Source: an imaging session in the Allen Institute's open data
# What motor cortex does while a mouse drinks: a silence, a relay and a stop cell

In this experiment one neuron in a mouse's motor cortex earned the animal its water. When the neuron fired a burst during a trial, a spout stepped closer. The aim was to watch that cell learn, and its overall output changed rather little. The striking events came after the work was done.

Each time the mouse drank, the neuron that had earned the drop fell silent, and more than half of the other recorded cells went quiet with it. A smaller group took over, on average one cell after another. The last of them waited for the final lick, whether that came after one second or six, and then usually fired. Several of these cells were almost mute while the mouse rested. In this patch of cortex, drinking is a distinct state, with its own pattern of activity and a marked ending.

## The circuit and the task

The cells lie about 125 micrometres deep in primary motor cortex, in the upper part of layer 2/3. Excitatory neurons in this layer combine input from sensory cortex, frontal cortex and thalamus. They excite one another and the deeper neurons that carry commands out of the cortex, and local inhibitory cells keep most of them quiet most of the time.

The mouse, an eight-month-old female, made the calcium indicator GCaMP6s in her excitatory neurons, so that they brightened when they fired. Twenty-three cells, chosen by the experimenter from a field 0.8 millimetres wide, were followed at 19 images per second, through almost four minutes of rest and then 25 minutes of the task. A "burst" here means a brightening of at least three times a cell's noise. It probably reflects several spikes, and single spikes would mostly be missed.

One cell, the conditioned neuron, controlled the spout. Each trial began with the spout withdrawing and a tone sounding. Brightness above a threshold then stepped the spout forward, and about eleven steps within ten seconds brought it into position for a lick to release water. The next trial waited for a pause of several seconds and for the neuron to be quiet.

The mouse succeeded on 62 of 99 trials, typically in 5.9 seconds. One or two bursts sufficed on 59 of those 62 hits. She then drank for a median of 2.8 seconds, about 22 licks, in bouts that ranged from 1.2 to 6.2 seconds. Her earlier training is not recorded.

## 1. Drinking divides the population

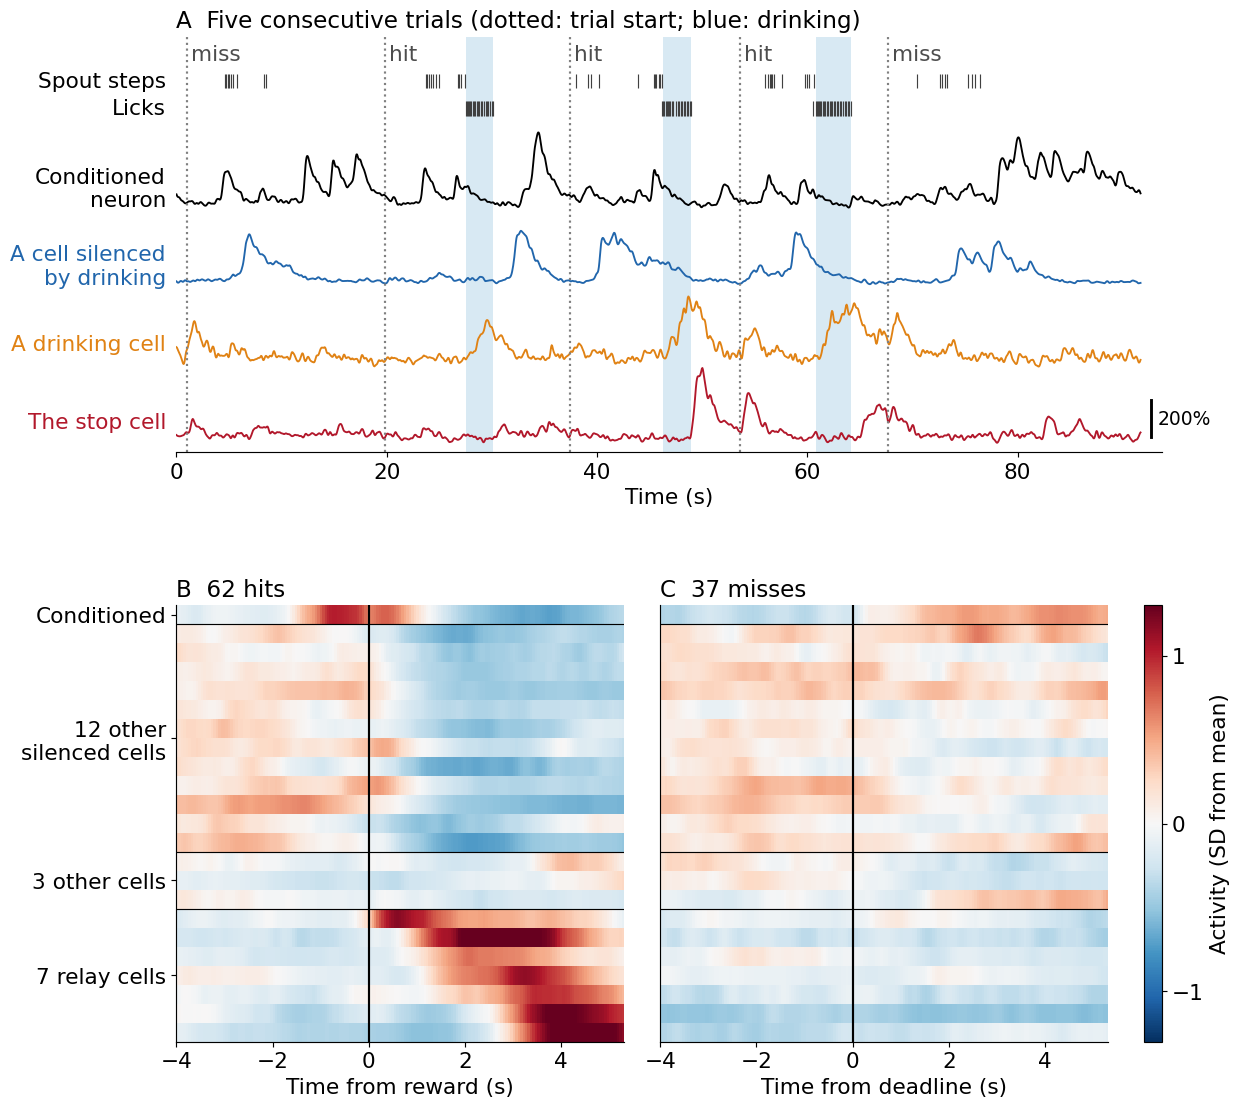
Thirteen of the 23 cells, including the conditioned neuron, dimmed during drinking, and five brightened, in each case by more than randomly shifted timing would produce. Two more became active as drinking ended (panel B).

The suppression was deep. The twelve silenced neighbours averaged 7.1 bursts per minute during trials and 0.6 per minute during drinking. Four of them never began a burst during established drinking, from half a second after reward to the last lick. Cells chosen on half of the rewards fell just as far on the other half, from 6.6 to 0.4 bursts per minute. Meanwhile the most strongly recruited cell went from 1.6 to 16.5 bursts per minute.

The end of a trial was not enough to cause this. After a missed deadline the same twelve cells carried on at 5.6 bursts per minute, and the drinking cells stayed off (panel C). Licking does move the brain by a micrometre or two, but each of the eighteen cells kept its direction of change at moments when the tissue was nearly still. A change in background glow would not abolish bursts in some cells and add them in others.

Two mechanisms are plausible. The silenced cells may be driven by whatever the mouse does while waiting, such as fidgeting or whisking, and lose that drive when she settles to drink. Or drinking may recruit local inhibition. Inhibitory neurons in mouse motor cortex are known to respond to rewards and to cues that predict them (Lee and colleagues, eLife, 2022), but they were not visible here. This session cannot separate the water from the licking, or from any change in arousal that came with them.

## 2. The neuron that earns the water falls silent during the drink

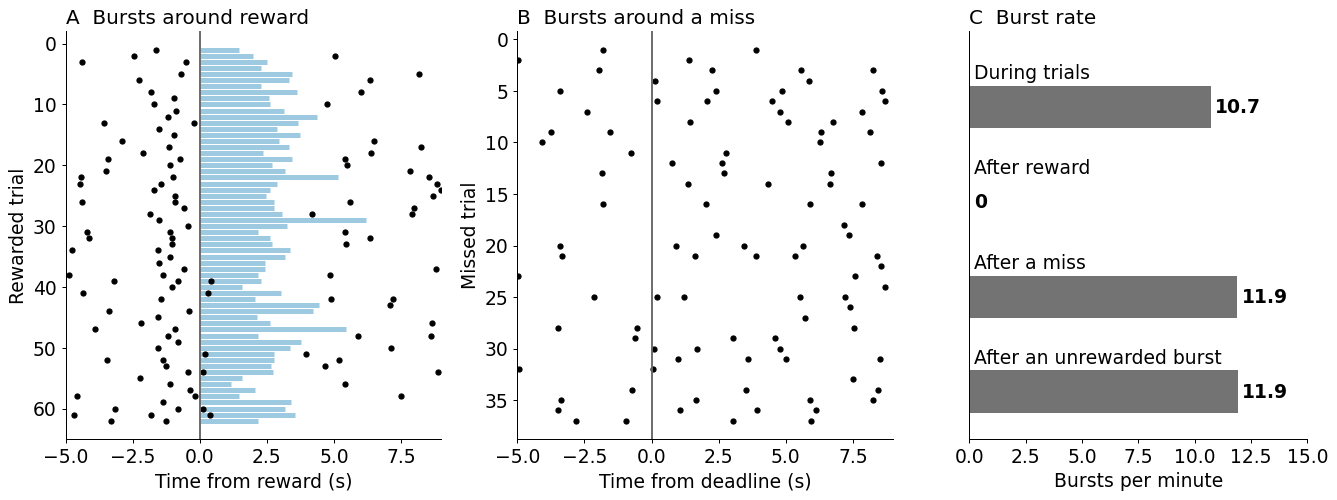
Each dot above is a burst of the conditioned neuron, and the blue bars are drinking. During trials the cell burst 10.7 times per minute. At that rate it should have produced about 33 bursts between 0.5 and 3.5 seconds after the 62 rewards. It produced none. Six bursts fell in the first half second, and after that the earliest came at 3.9 seconds. The pause always outlasted the last lick by more than a second.

Every reward follows a burst, so the cell might simply have been spent. It was not. After large bursts that brought no water, it fired 11.9 times per minute over the matching interval. It also fired 11.9 times per minute just after missed deadlines, when its activity could no longer move the spout. The rule that the cell must be quiet before the next trial is an unlikely explanation too, since that rule applied after misses as well. And the pause was there from the first reward of the day.

So the cell's firing depended heavily on whether the mouse was drinking, and was no greater when firing was useful. The cell was actually brighter just after misses than during trials, about 80% above baseline against 44%. During drinking it probably shares the inhibition, or the loss of drive, that quiets its neighbours.

The silence began only after the water arrived: those six early bursts match the cell's usual rate. A fast reward signal could therefore find the cell still firing, although the last burst before a reward typically began 1.2 seconds earlier. One guess is that the silence helps learning, by keeping later, irrelevant bursts from sharing the credit.

## 3. Seven cells form a loose relay through the drink

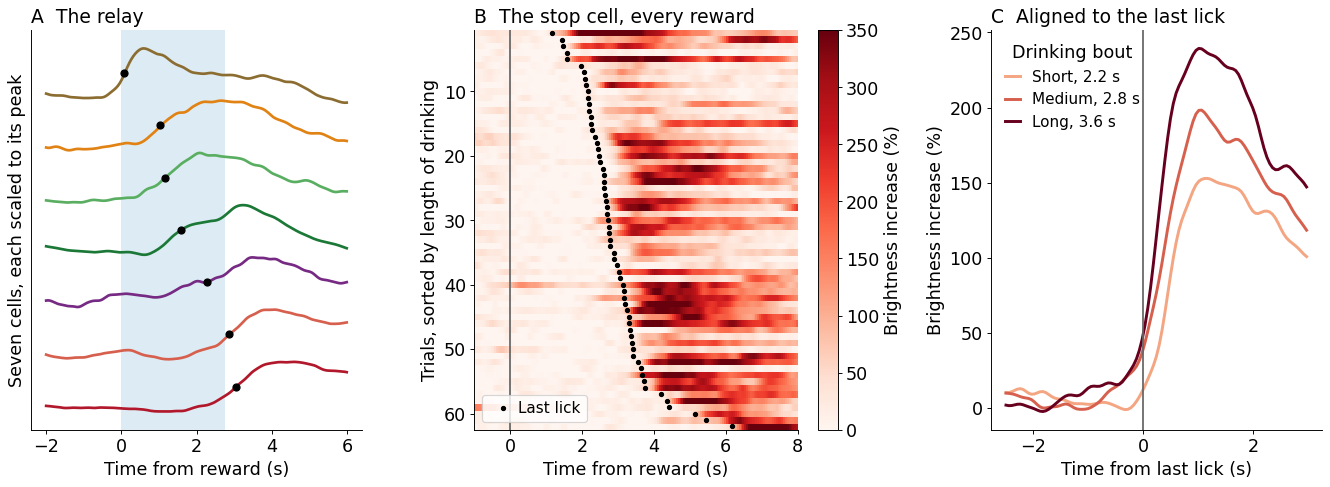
The cells that came on did so in order (panel A, where blue marks a typical bout). Their average responses reached half height at 0.1, 1.0, 1.2, 1.6, 2.3, 2.9 and 3.0 seconds after reward. The order was nearly the same on alternate rewards, and in the first and second halves of the session, with rank correlations of 0.96 and 0.99. The second and third cells were too close to separate, as were the fourth and fifth.

The sequence is much tidier on average than on any one trial. Individual cells took part, meaning that they brightened by at least their own baseline level, in 34 to 76% of drinks. A typical drink recruited four of the seven, and hardly any recruited all seven. Nor were these cells reserved for drinking: 40 to 70% of their bursts came at other times.

The cells also kept different clocks. The first came on with the start of licking, regardless of how long the bout would last. The second shifted only 0.2 seconds later for each extra second of drinking. The last shifted almost second for second.

A chain in which each cell triggers the next would be fragile with so many links missing, although unrecorded cells could fill the gaps. A simpler reading is that each cell listens to a different stage of the act: reaching the spout, steady lapping, and finishing. The order would then come from the behaviour and its sensory consequences.

## 4. A stop cell marks the last lick

The final cell of the relay was the most precisely tied to the end of drinking (panels B and C above). It stayed dark through nearly the whole bout, began to rise at about the last lick, and reached half height a median of 0.40 seconds after it. On half of the trials with a clear response, that delay lay between 0.26 and 0.66 seconds. At its average peak, one second after the last lick, the cell was three times as bright as at baseline.

It burst at the end of 47 of the 62 drinks, but at the equivalent time after only 2 of the 37 misses. For every extra second the mouse drank, its response came 0.90 seconds later (95% confidence interval, 0.79 to 0.98). This is therefore not a slow response to water or a timer started by reward. It follows the moment the mouse stops.

The two cells before it in the relay also brightened at that moment, and one burst at the end of 46 drinks. Their timing was looser, shifting about 0.6 seconds per extra second of drinking. For one of them, reward time predicted activity as well as the last lick did. Activity locked to the end of drinking has also been reported in larger recordings from this task (Daie and colleagues, bioRxiv preprint, 2026).

The stop cell responded somewhat more after longer drinks. It peaked about 150, 200 and 240% above baseline after short, medium and long bouts, although the trial-by-trial relation was weak (rank correlation 0.29). Only five isolated bouts of three or more licks went unrewarded, and just one drew a modest response. That hints that the cell needs a real drink to end, but five brief bouts cannot settle it. When the water valve was held open 25% longer from trial 59 onward, neither bout length nor the stop response changed much.

Cerebellar Purkinje cells are known to ramp their firing before a lick bout ends, and perturbing them can end one (Gaffield and colleagues, eLife, 2022). This cortical cell rises mostly afterwards, so it more likely reports the stop than commands it. It could be rebounding from inhibition, which would fit larger responses after longer bouts. It could equally be tied to what comes next, such as swallowing, closing the jaw or shifting posture.

## 5. The next trial wakes the network, but passes over the conditioned neuron

When the spout withdrew and the tone sounded, 15 of the 23 cells brightened and none reliably dimmed. They included ten of the twelve neighbours that drinking had silenced. The five fastest reached half height about a quarter of a second after the spout began to move. Nine followed between 0.3 and 0.6 seconds, and one took a full second. Sound, whisker contact and a startled movement could all contribute.

The conditioned neuron showed no reliable response, changing by just 4% of its baseline. That is probably by design: experimenters choose active cells that respond weakly at trial start, so that success requires something new (Daie and colleagues, 2026).

A drink left its mark until the next trial was under way. A typical burst took about a second to fade by half, yet the stop cell still held nearly two thirds of its response three seconds after the last lick, which suggests continued firing through the pause. At the end of the pause and for two seconds into the trial, the conditioned neuron's 22 neighbours revealed whether the previous trial had been rewarded with about 85% accuracy on held-out trials. Accuracy reached chance, 50%, by the fifth second. Beyond the first second, however, this was mostly lingering calcium. With that decay removed, accuracy fell from about 80% in the first second to about 60% in the next, when the stop cell had largely ceased firing.

The trace had no evident use. Activity just before a trial did not predict its success (46% accuracy), and the mouse did no better after a hit than after a miss (56% against 72%, a difference within chance). In these few cells it looks like the tail of the drinking state, although in larger populations stronger activity before a trial predicts a quicker finish (Daie and colleagues, 2026).

## 6. The conditioned neuron's total output did not grow

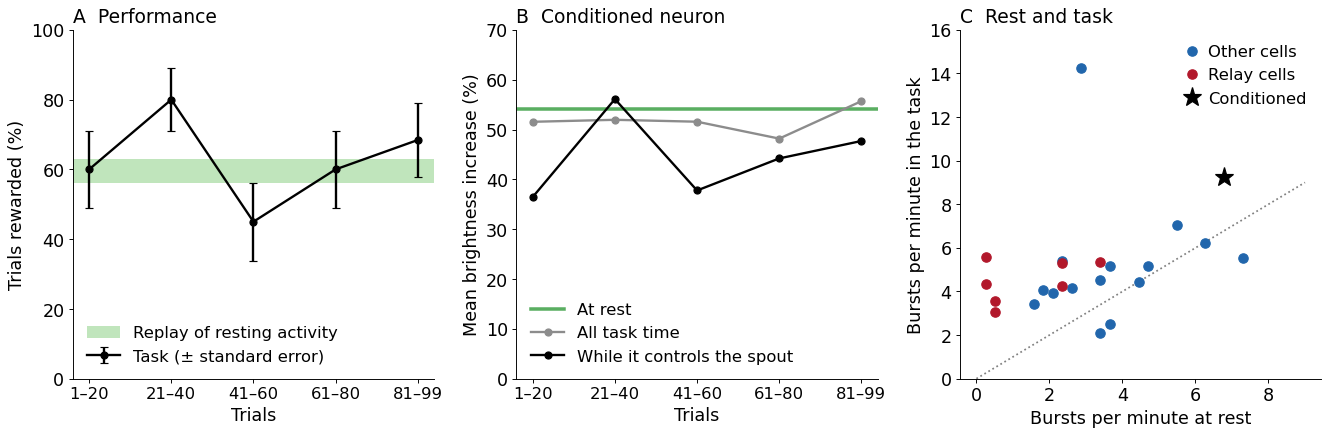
Across many sessions of this task, mice improve within tens of trials, and the conditioned neuron increases its activity more than its neighbours do (Daie and colleagues, 2026). The first 40 trials here fit that picture. Success rose from 60% in the first twenty trials to 80% in the next twenty, even though the task became harder. The threshold, lowered from 59% to 45% above the cell's baseline at trial 7, stood at 70% from trial 20 onward. The cell's rate during trials rose from 8.4 to 14.4 bursts per minute, and its activity climbed more steadily than any other cell's (rank correlation 0.54).

The gain held only in part. Success in the next three blocks was 45, 60 and 68%, and the differences among all five blocks are within chance. But the raised threshold may hide some improvement. Replayed through an approximation of the spout's control rule at the easiest threshold, the first twenty trials succeed about 60% of the time and the later ones about 85%. Over the whole session the cell's activity during trials kept only a weak upward drift (rank correlation 0.26), and one neighbour's rose more.

Its total output was remarkably constant. Averaged over trials and pauses together, it stayed 48 to 56% above baseline in every block, against 54% at rest (panel B). During the good spell, more of that activity fell inside trials.

Resting activity would in fact have done about as well as the mouse did. Replayed at the final threshold, it succeeds in 56 to 63% of ten-second windows, against a real figure of 63%. The rest period was short, so the replay is uncertain by about 16 percentage points either way.

The early rise could be modest learning about when to fire, or a change in engagement. A cell that already earns water on most trials may put the circuit under little pressure to change.

## 7. The task recruits quiet cells, while the conditioned neuron goes its own way

Activity came in sparse, large events. During the task the median cell burst 4.5 times per minute, with a range of 2.1 to 14.3, and was clearly bright 16% of the time. The median burst peaked about 200% above baseline, and one in ten exceeded 390%. These cells were hand-picked, so the layer as a whole is probably quieter.

At rest the median rate was 2.9 bursts per minute, and 19 cells were less active than in the task (panel C above). Four relay cells, including the stop cell, produced just six bursts between them at rest, where their task rates, drinks included, predict 63. A survey of resting activity would have largely overlooked some of the clearest signals in this patch.

Most pairs of cells were nearly independent, with a median correlation of 0.02. Yet pairs that fired together at rest tended to do so in the task: the two patterns of pairings correlated at 0.39, above every shuffled comparison. That suggests lasting shared inputs or connections, or cells that follow the same movements.

The conditioned neuron belonged to none of these partnerships. Its correlations with other cells ran from −0.24 to 0.15. During trials, the others together predicted 5% of its fluctuations in held-out data, compared with 23% for the median cell, although six more cells were about as unpredictable. The bursts that moved the spout were not part of a general surge. The other cells instead dimmed as it fired, on average from 55% to 41% above baseline, and dipped similarly when no reward followed.

## How far this reaches

These are 23 selected cells in one mouse on one day, so the fractions describe this sample only. The signals include some light from surrounding tissue, and absolute timings are uncertain by about a tenth of a second, in addition to the indicator's own lag. Licks were registered only when the tongue touched the spout, and other movements were not measured.

The task program also scheduled a few seconds of "blue light", starting 2.2 seconds after each reward or at each missed deadline. Whether any was delivered is not recorded, nor is the content of two earlier brain injections, which might have made cells light-sensitive. The scheduled light left no visible step in the signals and is a poor explanation for the main results: the silence began earlier, the stop cell followed the tongue, and neither appeared after misses.

The session shows a division of labour in time. Over half of these cells are more active while the mouse waits for water, others while she drinks it, and a few when she stops. The neuron wired to the spout, for all its special role, obeyed that schedule like its neighbours.

